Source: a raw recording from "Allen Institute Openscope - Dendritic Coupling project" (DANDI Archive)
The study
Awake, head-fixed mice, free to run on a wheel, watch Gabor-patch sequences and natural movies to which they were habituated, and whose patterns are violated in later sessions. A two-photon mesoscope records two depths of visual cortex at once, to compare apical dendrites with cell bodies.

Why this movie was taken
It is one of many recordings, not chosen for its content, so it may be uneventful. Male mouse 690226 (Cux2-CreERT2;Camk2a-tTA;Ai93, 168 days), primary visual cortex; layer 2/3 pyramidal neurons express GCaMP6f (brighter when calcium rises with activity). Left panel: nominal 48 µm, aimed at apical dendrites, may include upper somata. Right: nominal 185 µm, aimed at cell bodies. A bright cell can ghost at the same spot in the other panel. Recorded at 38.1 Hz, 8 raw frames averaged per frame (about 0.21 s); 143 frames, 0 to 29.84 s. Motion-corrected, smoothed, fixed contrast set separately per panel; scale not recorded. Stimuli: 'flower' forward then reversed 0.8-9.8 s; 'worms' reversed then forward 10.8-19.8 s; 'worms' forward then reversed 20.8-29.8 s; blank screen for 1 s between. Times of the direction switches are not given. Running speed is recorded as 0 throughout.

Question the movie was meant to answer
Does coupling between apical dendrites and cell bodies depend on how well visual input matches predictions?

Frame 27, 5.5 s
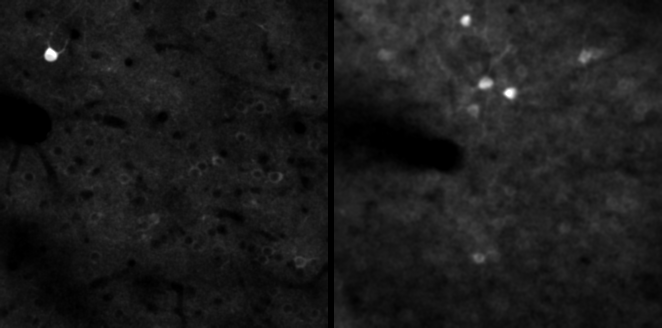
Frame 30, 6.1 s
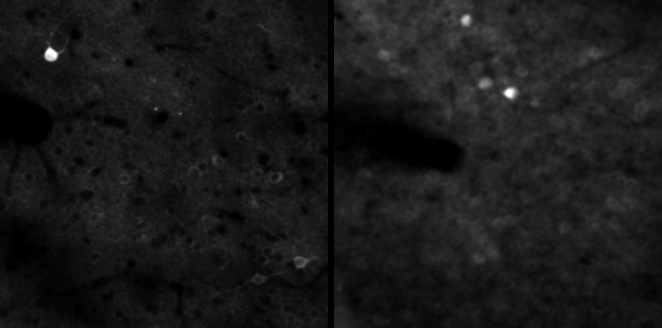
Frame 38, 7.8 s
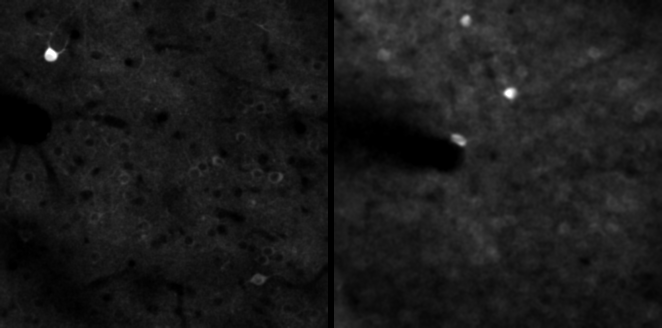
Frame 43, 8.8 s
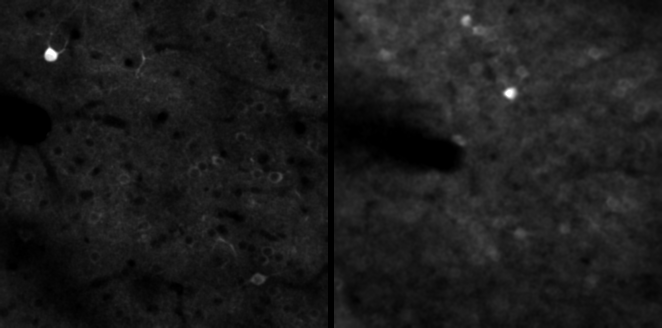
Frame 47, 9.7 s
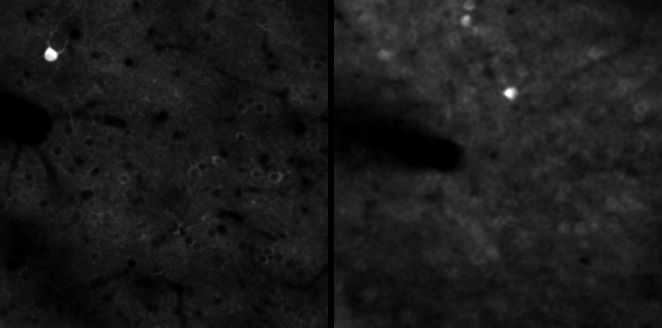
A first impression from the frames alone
Multi-cell deep activity gathers about 4 to 6 s after clip onset in all three clips. Seen: several deep somata are lit together at 5.5 s, from 15.3 to 16.8 s and at 25.2 to 25.4 s, while clip starts and the end of the middle clip are quiet. The middle clip uses different cells from the other two. Inference: if clip halves are equal, direction switches fall near 5.3, 15.3 and 25.3 s, so a response to motion reversal is possible and would bear on prediction. The roughly 10 s spacing could equally reflect a slow arousal or vasomotion rhythm near 0.1 Hz. The switch times are not given and one deep soma rises by 4.8 s, so the link is tentative.

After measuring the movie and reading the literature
Clips labelled as different films evoke matching sequences
In one pair of clips labelled as different films, the brain-cell activity that first looked like a mid-clip burst is part of an ordered sequence of about 5.5 seconds that recurs 20 seconds later, most simply because the same pictures were shown, although the pictures themselves could not be checked.

The first reader saw deep cell bodies light up together near the middle of three film clips and suggested a response to motion reversal, or a slow rhythm. The bursts are present in 3 of 3 clips, and deep activity at clip seconds 4-6 is about 1.8 times average. But two clip starts are also active, the shallow plane shows no such peak, and only 1 of 4 other film recordings has one, weakly.

The three clips are not alike. From about 4.2 s the first clip runs an ordered sequence of shallow cells, dendrites and deep cells, and the third repeats much of it 20.0 s later. Of the cells or dendrite spots active in both, 11 of 12 deep and 8 of 10 shallow peak within 0.43 s of the same moment; removing the ten strongest leaves the match. It is partial: 33 of 45 deep and 22 of 32 shallow active spots do not pass threshold in both. Clip 2 shares almost none, and the opening 3 s scarcely match. Motion, frame averaging or copied frames would not make it. Crosstalk may link some signals between planes but cannot repeat them in time.

Nearest in print, V1 answers repeated films with sparse, precisely timed episodes (PMC8397750). What is unexpected is only the labels: 'flower' and 'worms'. I infer, without having seen the stimulus, that both slots showed the same material after the switch. In another session of this mouse, 'Touch of Evil' forward responses reappear 3.7 s into a reversed-then-forward slot (16 shallow and 22 deep spots, against 8.0 and 12.1 expected), and not at equal position. This suggests a film restarting about 3.7 s into the slot rather than a switch at the midpoint; then the 5.5 s burst follows it by over a second.

A reversal transient as main cause is therefore not supported, though an added gain is not excluded. A 0.1 Hz rhythm does not explain cell order repeating at 20 s but not 10 s. Brightening near 16.2 s may include slight defocus.

Against my reading: another mouse with two clips of the same label shows no repeat; the deep plane failed a same-film control that the shallow plane passed; the shared sequence was not found in the mouse's other session; mixed titles rest on one pair. Untested: frames shown, switch times, averaging over repeats, pupil. The record reports none of this, and no dataset paper was found. The practical point is to check what was shown after the switch.

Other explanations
(1) Motion-reversal or surprise transient at mid-clip (0.12 as main cause). For: deep activity peaks near the middle of all three clips, and the peak in the same-mouse session is weakly positive. Against: clip 2 uses different cells; clips 1 and 3 share an ordered sequence to clip end; the match starts before the assumed 5.3 s; no peak in 3 of 4 other recordings. An added gain from surprise is not excluded.

(2) Slow arousal or vasomotion rhythm near 0.1 Hz (0.03). For: three peaks about 10 s apart. Against: cell-specific order repeats at 20.0 s and not at 10 s, r about -0.06. It could still scale activity; pupil is unavailable.

(3) Movement, focus, crosstalk, averaging or repeated frames (0.02 for the repeat; up to 0.2 for part of the 16.2 s peak). For: 6.6% of deep pixels brighten at 16.0-16.4 s in both panels, template correlation dips, and same-pixel cross-plane correlations reach 0.59. Against, for the repeat: shifts at most 0.2 px, lag-95 frame differences as large as neighbouring ones, ordered cells at separate places.

(4) Truly different films driving the same cells through similar features or chance (0.05). Against: 11 of 12 deep and 8 of 10 shallow peak times agree over about 5.5 s.

(5) Internally generated replay (0.03). Against: lag equals stimulus spacing within 0.05 s. Not tested against a no-stimulus period in this session.

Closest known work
Nearest: PMC8397750 (opened, passages): mouse V1 L2/3 responses to repeated natural movies are sparse episodes, precise in time and unstable in gain across weeks. Same: precise episodes, varying amplitude. Differs: identical full clips, no direction switch, no difference in title, one plane. What is left as new is only that clips with two different titles match here, which bears on this dataset's stimulus labels rather than on biology.
PMC10619982 (opened, passages): movie-fields; visual-cortical selectivity survives scrambled frame order. Differs: electrophysiology, no joined films.
PMC10860604 (opened, passages): pattern violation in somata and apical dendrites. Differs: Gabors and flow.
PMC10849505 and PMC6974354 (abstracts only): temporal-expectation violation in V1; soma-tuft coupling in L5. The abstracts do not mention this.

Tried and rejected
Motion, focus and duplicate-frame checks. ROIs active at the same phase in all three clips: two shallow, one deep, no excess over other lags. Registered main to same-mouse 15985577 (structure correlation 0.71 and 0.64) to identify the shared film: best r at most 0.06 for the shared sequence; clip 2's late part gave 0.24 deep against 41.1 s ('Touch of Evil' reversed start), not what its 'worms' label predicts, but carried by two or three cells, and time-reversed gave 0.22. Time-reversed matching elsewhere was weak. High values at the edge of the lag range in a check reflect slow calcium decay and were not counted. 15984928 worms-forward repeat at equal position was not clear in my measure, so some movies give little repeatable signal by this method.

